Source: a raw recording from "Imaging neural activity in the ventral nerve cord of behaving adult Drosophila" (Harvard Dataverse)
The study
The authors open the dorsal thorax of adult flies to reach the ventral nerve cord, and record calcium by two-photon microscopy while the tethered fly moves its legs on an air-supported ball.

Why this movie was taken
It is one whole trial of many, collected to assess the functional properties of DNa01, a pair of descending neurons (split-GAL4 SS00731 driving GCaMP6s and tdTomato). Left: x-z cross-section of the neck connective, cutting the axons; 0.166 µm/px horizontally, vertical is depth (scale unknown, spots elongated by the optics). Cyan is GCaMP6s (calcium), red is tdTomato (activity-independent), white is both. Cyan rising relative to red reports calcium; shifts or changes shared by both suggest tissue motion. Spots are not individually identified and may include other axons; the fly's left/right is unrecorded. Right: simultaneous infrared side view (0.7-233.5 s, black where missing); yellow is a computed tint on pixels that moved during that frame. 350 frames, 0.669 s apart, 0-233.5 s, each the mean of 2 scans, smoothed, no motion correction added. One camera snapshot per frame, so steps and walking direction are not resolved. No air puff was detected; there is no control group.

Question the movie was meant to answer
Does calcium in the labelled axons change during the trial, and how, if at all, do changes relate to each other and to the fly's movements?

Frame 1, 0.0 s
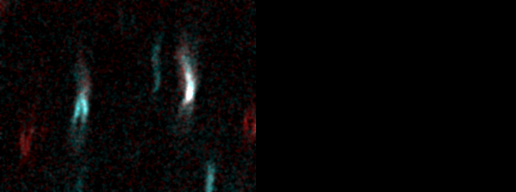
Descending neurons carry commands from the brain to the leg circuits of the ventral nerve cord, and their axons all pass through the neck connective, cut across here. DNa01 is a bilateral pair, so one axon should run down each side. When such a neuron fires, calcium enters through voltage-gated channels and GCaMP6s brightens within a fraction of a second, then fades over a second or more; frames 0.669 s apart therefore report bouts of firing rather than single spikes. Other work links DNa01 to turning during walking, which predicts that the two axons might sometimes diverge, but this trial must show whether they do.

Two prominent profiles, well apart, are probably the DNa01 pair. One is strong in both GCaMP6s and tdTomato; the other is dimmer, with GCaMP6s dominating its deeper part. Thinner GCaMP6s-dominated profiles, one beside the brighter axon and others deeper, and tdTomato-dominated ones at the lateral edges may be other fibres or tissue. The unequal marker balance cannot yet be read as unequal activity, since expression and resting calcium also set it; only each axon's change over time will tell. The fly is not yet on camera, so its behaviour at this moment is unknown.

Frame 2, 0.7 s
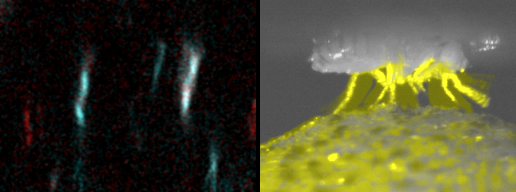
The fly is active as the camera view begins: several legs and the ball's surface all moved during this frame, so it is probably walking and turning the ball beneath it. One snapshot cannot exclude another vigorous leg movement, or show a direction.

In the neck, the connective itself is being displaced. Both probable DNa01 axons change tilt and outline, the GCaMP6s-dominated fibre beside the brighter axon leans with them, and the tdTomato-dominated lateral profile also changes shape. Firing would not bend tdTomato profiles, so movement of the body or neck is the likelier cause. The forked deep part of the dimmer axon is now a single strand; the fork was probably one axon caught in two positions by the averaged scans.

GCaMP6s extends farther along the shallower part of both axons, but their outlines have moved too, so a calcium rise cannot be separated from displacement. With no earlier view of the fly, whether firing accompanied the start of movement remains open.

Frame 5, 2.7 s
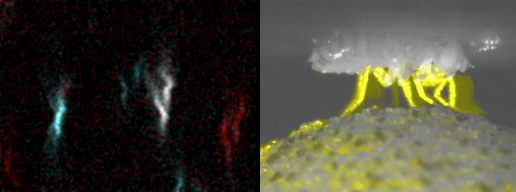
The fly keeps moving its legs throughout, and by the end its neck connective has been carried bodily sideways and deeper. Both probable DNa01 axons, the thin GCaMP6s-dominated fibre and the tdTomato-dominated lateral profiles shift together, one of the latter coming fully into view. The jump comes within the last frame interval; before it, the profiles changed shape but stayed near their earlier positions. As it happens, an outstretched leg is drawn in toward the body and less of the ball's surface moves, so a change of posture or slowing of walking may be pulling on the neck, though one coincidence cannot show cause.

The brighter axon, its thin neighbour and a tdTomato profile now appear doubled together, supporting the idea that forks are one structure caught in two positions.

GCaMP6s in the dimmer axon extends farther briefly, then shortens, while its shape also changes. Neither axon shows a lasting rise relative to tdTomato, so no firing change can be claimed.

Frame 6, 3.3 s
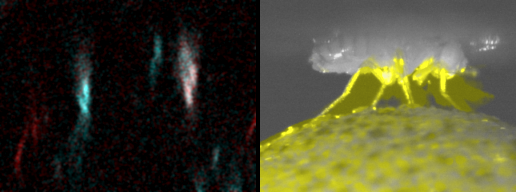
The neck connective swings back the other way and shallower, reversing the last displacement. Both probable DNa01 axons, the thin GCaMP6s-dominated fibre and the tdTomato-dominated lateral profiles travel together: one lateral profile comes fully into view as the opposite one slips almost out. The spacing between the two axons hardly changes, so the tissue is being carried as a unit. Meanwhile the fly spreads its legs, one reaching far out along the ball, and much more of the ball's surface moves. With the earlier drawing-in of a leg, this second pairing strengthens the idea that posture and leg forces pull on the neck, though it still cannot show cause.

The brighter axon is single again, supporting the view that its fork was one fibre caught in two positions. Its deeper part leans slightly toward tdTomato while the dimmer axon stays GCaMP6s-dominated. That could be a small calcium fall in one axon, but after such a large displacement one frame cannot establish it.

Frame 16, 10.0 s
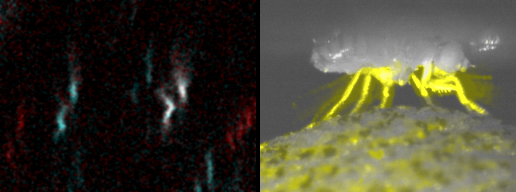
The brighter probable DNa01 axon shows the trial's first believable calcium change, a dip and a return. The tdTomato lean noted at 3.3 s deepens by 4.0 s and holds to 7.4 s despite repeated shape changes; the axon then turns back from 8.0 s and is balanced by 9.4-10.0 s, close to where it began. GCaMP6s relative to tdTomato drops by roughly a quarter and recovers. Displacement alone should affect both markers alike, so this neuron probably fired less for about four seconds, then more again. The dimmer axon does not follow: it keeps a strong GCaMP6s lead through the dip, then loses about a fifth of it at 8.7 s and stays lower at 10.0 s, as its partner recovers. The pair may therefore be diverging. In other work the left-right difference in DNa01 firing tracks rotation (PMC12279373), but turning cannot be seen here.

The fly keeps moving its legs, but the ball's surface generally moves less from 8.0 s, and by 10.0 s one leg is folded beneath the body. The brighter axon's recovery thus coincides with a possible slowing or change of gait; one overlap cannot establish a link. Both axons kink or double together at 4.7 and 10.0 s, confirming continued tissue motion.

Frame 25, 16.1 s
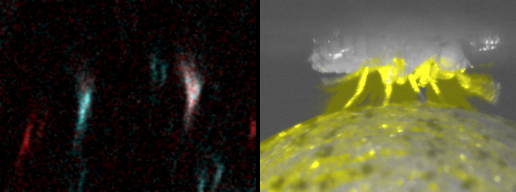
The brighter DNa01 axon keeps its restored calcium for a few seconds, then dips again. It stays at balance or a slight GCaMP6s lead from 10.0 to 13.4 s, loses about 30% of its GCaMP6s relative to tdTomato by 14.7-15.4 s, and has only begun to turn upward at 16.1 s. The level before this fall matches the opening frames, so two dips in ongoing activity describe the trace better than one bout of extra firing. A fall over a second or two fits reduced firing followed by calcium clearance and slow GCaMP6s decay, and the trend outlasts several tissue displacements.

The dimmer axon has meanwhile been sliding: its GCaMP6s lead weakens from 11.4 s and comes close to balance at 14.1-14.7 s, then rebuilds at 15.4-16.1 s while its partner stays low. The pair therefore partly shares a dip, with the dimmer axon falling and recovering earlier.

The ball's surface moves extensively at 14.7-16.1 s, and a blurred leg is swinging off the ball at 16.1 s. As at 3.3 s, lower calcium in the brighter axon accompanies vigorous movement, a pairing that still needs repetition. Between 13.4 and 14.7 s the connective swings deeper and sideways, then back shallower, carrying all the profiles together.

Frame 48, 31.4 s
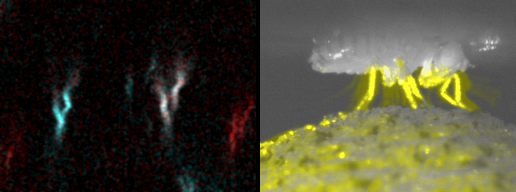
Both probable DNa01 axons regain calcium, then drift apart in timing. The brighter one recovers from its dip within about a second and a half of 16.1 s and stays near balance, with a slight tdTomato lean around 24.1 s, a small GCaMP6s lead at 24.8-28.8 s and a return to just under balance at 30.8-31.4 s. These later swings are too small to call separate bouts. The dimmer axon changes more: its GCaMP6s lead is lowest around 20-23 s, then climbs by about two fifths to 28.8-31.4 s, while its partner stays level or eases. Firing has probably risen in this neuron alone, as unequal drive to the two sides would produce.

The suggested pairing of lower calcium with vigorous movement now weakens: the ball's surface moves extensively at 21.4 and 28.8 s without a dip, and little at 26.1 s without a distinctive rise.

Both axons double together at 24.1, 28.8 and 31.4 s, and the whole connective has shifted sideways by 31.4 s, bringing one tdTomato lateral profile well into view, so the fly's movements probably still tug on the neck.

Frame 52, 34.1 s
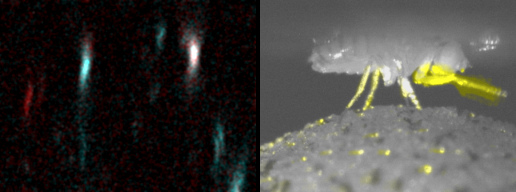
The fly stops walking, and the dimmer DNa01 axon is probably already losing calcium. The ball's surface moves extensively until 32.8 s, less at 33.5 s, and hardly at all by 34.1 s. Several legs are then planted almost still, while a foreleg, or the pair held together, stretches off the ball below the head and keeps moving. This could be grooming or a stretch; one snapshot cannot tell.

The dimmer axon stays GCaMP6s-dominated, but its lead shrinks by about a quarter between 31.4 and 34.1 s, as the ball slows. The brighter axon stays near balance. It intensifies sharply at 34.1 s, but in both markers, so its signal has probably been concentrated by steadier tissue or better focus rather than by calcium. Slow GCaMP6s decay could still hide a recent fall in its firing.

Both axons are doubled at 32.8 and 33.5 s, then become single and straight at 34.1 s, as expected if leg-driven motion made the scans disagree. The connective has also shifted shallower and sideways, carrying one tdTomato lateral profile out of view and deeper GCaMP6s-dominated fibres in.

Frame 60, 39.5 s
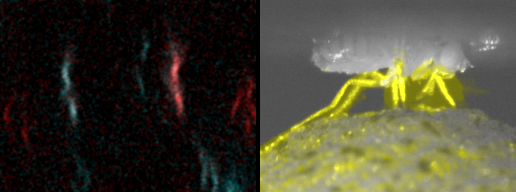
Both probable DNa01 axons lose calcium while the fly stands. Four visible legs stay planted and the ball is still from 34.8 to 36.8 s, while the outstretched leg or pair keeps moving and bending, possibly grooming. Over those seconds the brighter axon slides from balance to a clear tdTomato lead, and the dimmer one goes from GCaMP6s-dominated to near balance. Its thin neighbour and the deep fibres keep their GCaMP6s dominance, so this is not a general loss of that signal. The probable cause is reduced firing in both neurons around the stop, with the slow decay suspected at 34.1 s delaying its appearance.

Legs and ball move again at 37.5 s and vigorously by 38.8 s. The dimmer axon then regains a modest GCaMP6s lead, but the brighter one stays low through 39.5 s, so walking-like movement alone does not promptly restore its calcium.

The connective still deforms at 36.1 s with the ball at rest, so walking is not the only thing that moves it; resumed activity swings it deeper, then shallower.

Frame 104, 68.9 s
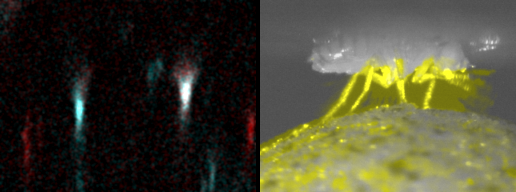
Both probable DNa01 axons recover calcium once the fly is moving again, so the dip around its pause was a passing one. The brighter axon goes from a clear tdTomato lead at 39.5 s to a slight one by 44.2 s and near balance by 46 s, several seconds after legs and ball moved again at 37.5 s. The dimmer axon, already leading in GCaMP6s, strengthens to its walking level by about 48 s and keeps a strong lead. Renewed firing in both neurons is the likely cause.

The pair then separates while the fly keeps walking. From a brief GCaMP6s lead at 60.2 s the brighter axon falls by over a third to a tdTomato lean at 62.2-63.6 s, while its partner holds and then rises to one of its strongest leads at 64.9-67.6 s. The ball is moving vigorously during this dip, so it is not another stop. One neuron firing less while the other fires as much or more suits a turning-related pair, though turning itself cannot be seen. Calcium therefore does not simply scale with movement.

At 68.9 s both axons are concentrated and straight while the legs move. The brighter one gains in both markers, so tissue position or focus probably explains its extra brightness.

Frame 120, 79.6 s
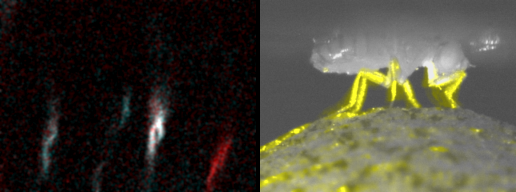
Calcium falls in the dimmer probable DNa01 axon as the fly slows, while its partner holds steady. The dimmer axon keeps a strong GCaMP6s lead through 76.3 s, then declines in every frame and has lost nearly half of it by 79.6 s, when it is close to balance. The brighter axon dips slightly toward tdTomato around 70.9-71.6 s, then stays near balance to the end. The thin neighbour remains GCaMP6s-dominated. Most of the dimmer axon's fall comes at 76.9-78.3 s, before the large tissue shift, and that shift leaves the brighter axon's balance unchanged, so reduced firing in one neuron is the likelier cause.

The ball's surface moves extensively until 74.3 s, less at 76.3 s, somewhat more at 77.6 s, and less again at 79.6 s, when the legs shift only slightly. By then the connective has swung sideways and deeper, as at 2.7 s, bringing one tdTomato lateral profile well into view. At 76.3 s both axons and the other profiles split by a similar sideways distance, strong support for one tissue caught in two positions.

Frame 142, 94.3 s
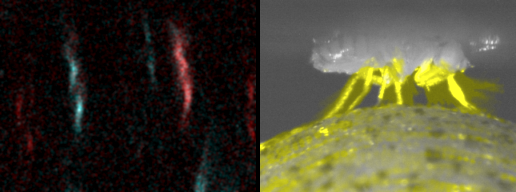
Calcium falls in both probable DNa01 axons as the fly stops again, repeating the pattern around its 34 s pause. The ball and legs are nearly still from 81.6 s to 86.3 s. The brighter axon slips from balance into a tdTomato lead, clear by 83-84 s and stark by 86.3 s. The dimmer one, already falling, passes balance near 81.6 s and reaches a clear tdTomato lead by 84.3 s. The thin neighbour keeps its GCaMP6s dominance, so reduced firing in both neurons is the likeliest explanation.

Movement resumes at 87.0 s and is vigorous by 89.0 s while calcium lags. The dimmer axon is back at balance by 88.3 s, leads by 89.0 s and leads more strongly by 94.3 s. The brighter one starts up about one frame later and recovers only partly, to 91.0 s; it then sinks back to a strong tdTomato lead at 94.3 s, a relapse that begins as the ball nearly stops at 91.7 and 93.0 s. This second cycle strengthens the link with stopping, and the pair now diverges, though turning cannot be seen.

The connective has swung back shallower, and both axons double together at 89.7 s.

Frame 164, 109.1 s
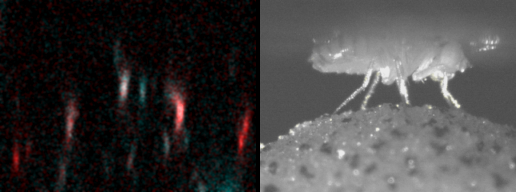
Calcium is falling in both probable DNa01 axons as the fly comes to a complete stop, a third pairing with standing. First, the brighter axon climbs from its strong tdTomato lead at 94.3 s to only a slight one by 98.3-101.0 s. During that same recovery the ball halts briefly, at 99.0 and again at 101.0 s, and the dimmer axon loses its GCaMP6s lead, dropping to or just below balance by 99.7-101.0 s. A brief halt can thus accompany a fall in one neuron alone. The dimmer axon regains a modest lead at 101.7-105.0 s, as the ball moves.

The ball slows again by 106.4 s and by 109.1 s nothing moves. The dimmer axon reaches a tdTomato lean and the brighter one a clear tdTomato lead, while the thin neighbour remains GCaMP6s-dominated. Reduced firing in both is likely.

An extra fibre carrying both markers now appears between the pair, without a matching duplicate of the brighter axon. The connective has probably shifted along the neck or changed depth, exposing another cross-section, but the fall was under way before it.

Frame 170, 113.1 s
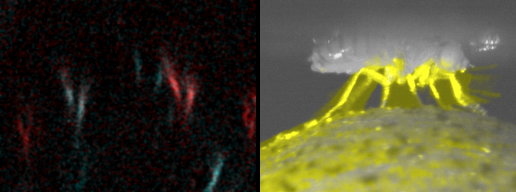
Firing probably resumes in the dimmer DNa01 axon as the fly starts moving again, while its partner stays low. During the pause, with legs and ball almost still until one leg shifts at 111.1 s, both axons hold a tdTomato lead. The extra fibre is gone by 109.7 s and the usual cross-section returns, yet the lead persists, so the fall was not just a change of view. Because the connective moved while the legs were still, something else, perhaps the neck or abdomen, also shifts it.

Vigorous movement begins by 111.7 s. The dimmer axon still leans toward tdTomato in that frame, climbs at 112.4 s, and leads slightly in GCaMP6s by 113.1 s, whereas the brighter one remains strongly tdTomato-dominated. Both bend and double together, so motion alone poorly explains a gain in only one. For a third time the dimmer axon recovers first. Its signal rises with or just after the movement, as a slow indicator would show even if firing came first, so the order of firing and movement stays open.

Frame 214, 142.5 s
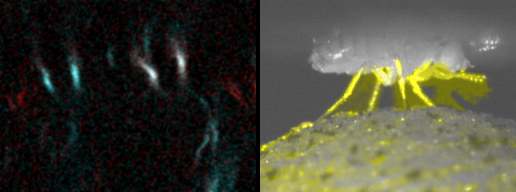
Both probable DNa01 axons regain calcium as the fly keeps moving, completing a third cycle of falling around a stop and recovering after it. The dimmer axon strengthens its GCaMP6s lead by 117.8 s and holds it. The brighter one goes from a clear tdTomato lead at 113.1 s to only a slight one at 117.8 s, reaches balance or a small GCaMP6s lead by 123.1 s, and then stays near balance. Renewed firing in both is likely, with the brighter axon again lagging by several seconds. The recovery outlasts repeated doubling and bending, so tissue motion explains it poorly.

By 142.5 s a leg, or a pair held together, stretches off the ball while the ball still moves. The connective has swung shallower and sideways, bringing deep GCaMP6s-dominated fibres into view, much as at 34.1 s, so this posture may pull the neck a particular way. Both axons and the thin neighbour double by similar distances, and neither axon has yet lost calcium.

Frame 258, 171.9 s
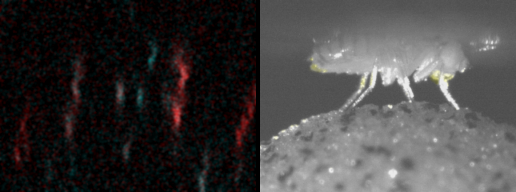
Both probable DNa01 axons lose calcium as the fly stands still, a fourth such pairing. First comes a short halt at 143.2-143.8 s, with forelegs moving off the ball. The brighter axon falls from balance to a clear tdTomato lean by 144.5-146.5 s, while its partner keeps a strong GCaMP6s lead, so one neuron alone probably fired less. Over the following walking the brighter axon climbs unevenly to a GCaMP6s lead at 160.6-163.2 s.

The ball stops at 163.9 s and stays still. The forelegs keep moving until about 166.6 s, then all legs are planted. Both axons decline over the next six seconds: the brighter one reaches a stark tdTomato lead, and the dimmer one passes balance near 167 s to a tdTomato lean. The thin neighbour remains GCaMP6s-dominated, so reduced firing in both is likely.

While the fly stands, the connective sinks deeper at 165.9, 168.6 and 171.3 s, about every 2.7 s, exposing extra fibres in the last two. A slow internal pumping movement is a possible cause. The low ratio is the same at each position, so displacement does not create it. At 143.2-143.8 and 163.9-165.2 s, with forelegs off the ball, the connective lies shallow, supporting the posture link for standing; stretches during walking at 157.2 and 161.9 s lack the shift.

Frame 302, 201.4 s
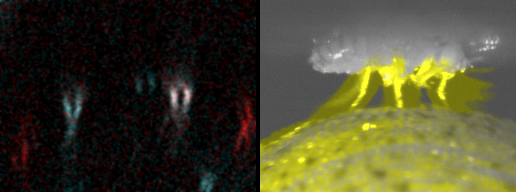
Both probable DNa01 axons regain calcium after the fly starts moving again, completing a fourth cycle. At 176.6 s a leg swings off the ball, whose surface has just begun to move, yet both axons still lean toward tdTomato, the brighter one starkly. The usual cross-section is back by then, so the earlier fall was not just a change of view. The dimmer axon turns up at 177.3 s and is clearly GCaMP6s-dominated by 179.3 s. The brighter one turns up about a frame later, softens its tdTomato lead by 180.0 s, and then wavers between a moderate and a slight lean until it nears balance at 200.0-201.4 s. Renewed firing in both is likely.

The dimmer axon does not hold its level. It weakens around 190.0 s while the ball moves, then falls by nearly half, to near balance, as the ball slows and briefly halts at 198.0-199.4 s; it is recovering by 201.4 s. The brighter axon rises through that halt, so the pair moves in opposite directions, much as around 99-101 s. A single still frame at 192.7 s brings no fall in either, so a halt's length may matter.

At 186.7 s both axons split widely, by similar distances, as vigorous movement tugs the connective. The changes outlast this, so displacement explains them poorly.

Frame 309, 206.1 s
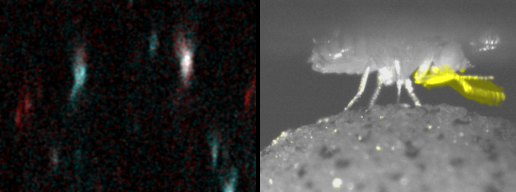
The fly stops walking and probably begins grooming, and both DNa01 axons are just starting to lose calcium. The ball slows through 204.7 s and is almost still from 205.4 s, with four visible legs planted. Two limbs now separate in the stretch off the ball below the head, favouring a pair of forelegs rubbing together, as suspected at 34.1 s.

The brighter axon moves from a slight tdTomato lean at 202.7 s to balance or a small GCaMP6s lead at 204.0-205.4 s, suggesting slightly more firing as walking ends; by 206.1 s it has slipped back. Its partner strengthens its GCaMP6s lead to 204.0 s, then loses about a quarter of it by 206.1 s, again falling with the stop, as at 34.1 s. Two frames of stillness are too few to show how far the fall will go.

The connective swings shallower, carrying both axons together and bringing deep GCaMP6s-dominated fibres into view. This repeats the 34.1 and 163.9 s displacements, when the forelegs were also off the ball and the fly stood.

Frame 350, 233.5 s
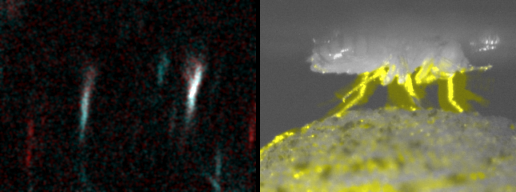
Both probable DNa01 axons lose calcium while the fly stands and grooms, then regain it as vigorous walking-like movement returns, a fifth cycle. From 206.7 to about 220 s the ball is nearly still while the forelegs rub and sweep toward the head. After a short spell with the legs nearly still, the hindlegs stretch out behind the abdomen from about 223.4 to 228 s, probably rubbing. The brighter axon falls to a stark tdTomato lead by 211-213 s and its partner passes balance to a clear one. Both stay there throughout, as low as in quiet standing, while the thin neighbour stays GCaMP6s-dominated. Leg movement alone therefore does not keep these neurons' calcium up.

The ball begins to move at 228.8 s with both axons still low, and movement becomes vigorous by about 232 s. The dimmer axon turns up at 230.1 s and the brighter about a frame later. By 233.5 s the brighter axon is back at its walking level, near balance, while its partner has only a slight GCaMP6s lead, well short of its earlier walking level. The dimmer axon thus again rises first, but here its partner recovers more completely. Extra fibres at 210.8 and 224.1 s reflect displacement, but the low ratio spans several tissue positions. Whether firing drives walking or follows it remains open.

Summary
Descending axons carry brain commands through the neck to leg circuits in the ventral nerve cord. Firing admits calcium, so GCaMP6s brightens against tdTomato, then fades over seconds. Two prominent profiles are probably the DNa01 pair.

While the fly moved its legs and the ball, the dimmer axon stayed mostly GCaMP6s-dominated and the brighter one hovered near balance. Each also changed without its partner: the brighter axon dipped at 4-7 and 62-64 s, and the dimmer one fell around brief halts at 99-101 and 198-200 s.

Five times the fly stood still for several seconds, and both axons lost GCaMP6s relative to tdTomato: from about 34, 82, 107, 164 and 205 s. Each fall took several seconds, and each time the ratio recovered after movement resumed, partly or fully. During the last stop the legs kept moving, probably grooming, yet calcium stayed low. Firing therefore probably fell in both neurons when walking-like movement ceased. The connective was displaced repeatedly, carrying all profiles together.

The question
Yes for calcium and standing, only partly for the rest. Calcium very probably changes in both axons. With the ball still rather than moving, GCaMP6s in each is about 60% lower while its tdTomato stays within about 5%, and the thin neighbour's GCaMP6s does not drop, so displacement or a general loss of signal explains the falls poorly. Axon pairs in another trial of this fly, and in two other flies, also lose GCaMP6s against tdTomato while standing. Published recordings likewise show DNa01 hyperpolarized when a fly briefly stops (PMC12279373).

The coupling is to walking versus standing, not to amount of movement: within movement, neither ratio follows ball motion. Brief halts have mixed effects: the dimmer axon alone falls at 99-101 and 198-200 s, the brighter alone at 143-146 s, and neither at 192.7 s. The two axons share the stops, but during sustained movement they are essentially uncorrelated. Cell identity, turning, and whether firing leads or follows walking remain unresolved; this driver also labels some ascending neurons, and occasionally two descending neurons per side (PMC12279373).

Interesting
First, calcium stays low while the standing fly grooms with forelegs, then moves its hindlegs (about 209-228 s), as low as in quiet standing. DNa01 may be tied to walking rather than to leg movement generally. I am confident of the low calcium, moderately so of the grooming. Scoring leg behaviour from full-rate video across many trials would test it.

Second, the dimmer axon turns upward first after all five long stops, by about 0.7-3 s, and the axons diverge during movement (clearest at 62-67 and 198-201 s). Divergence could reflect turning, since the left-right difference in DNa01 firing tracks rotation in other work (PMC12279373); the early rise could instead come from unequal expression or calcium sensitivity. My confidence in the turning reading is low. Measuring ball rotation alongside each axon's normalised ratio would separate these.

Third, the connective lies shallower when the fly stands with forelegs off the ball (34, 143, 164 and 205-219 s) than when all legs are planted, and in quiet standing it sinks deeper about every 2.7 s (166-174 s). Foreleg posture may pull on the neck, and slow internal pumping may add the rhythm. Confidence is moderate for the posture link and low for its cause; the rhythm is sampled only every 0.67 s. Tracking tdTomato position against leg, head and abdomen posture at higher rate would test both.

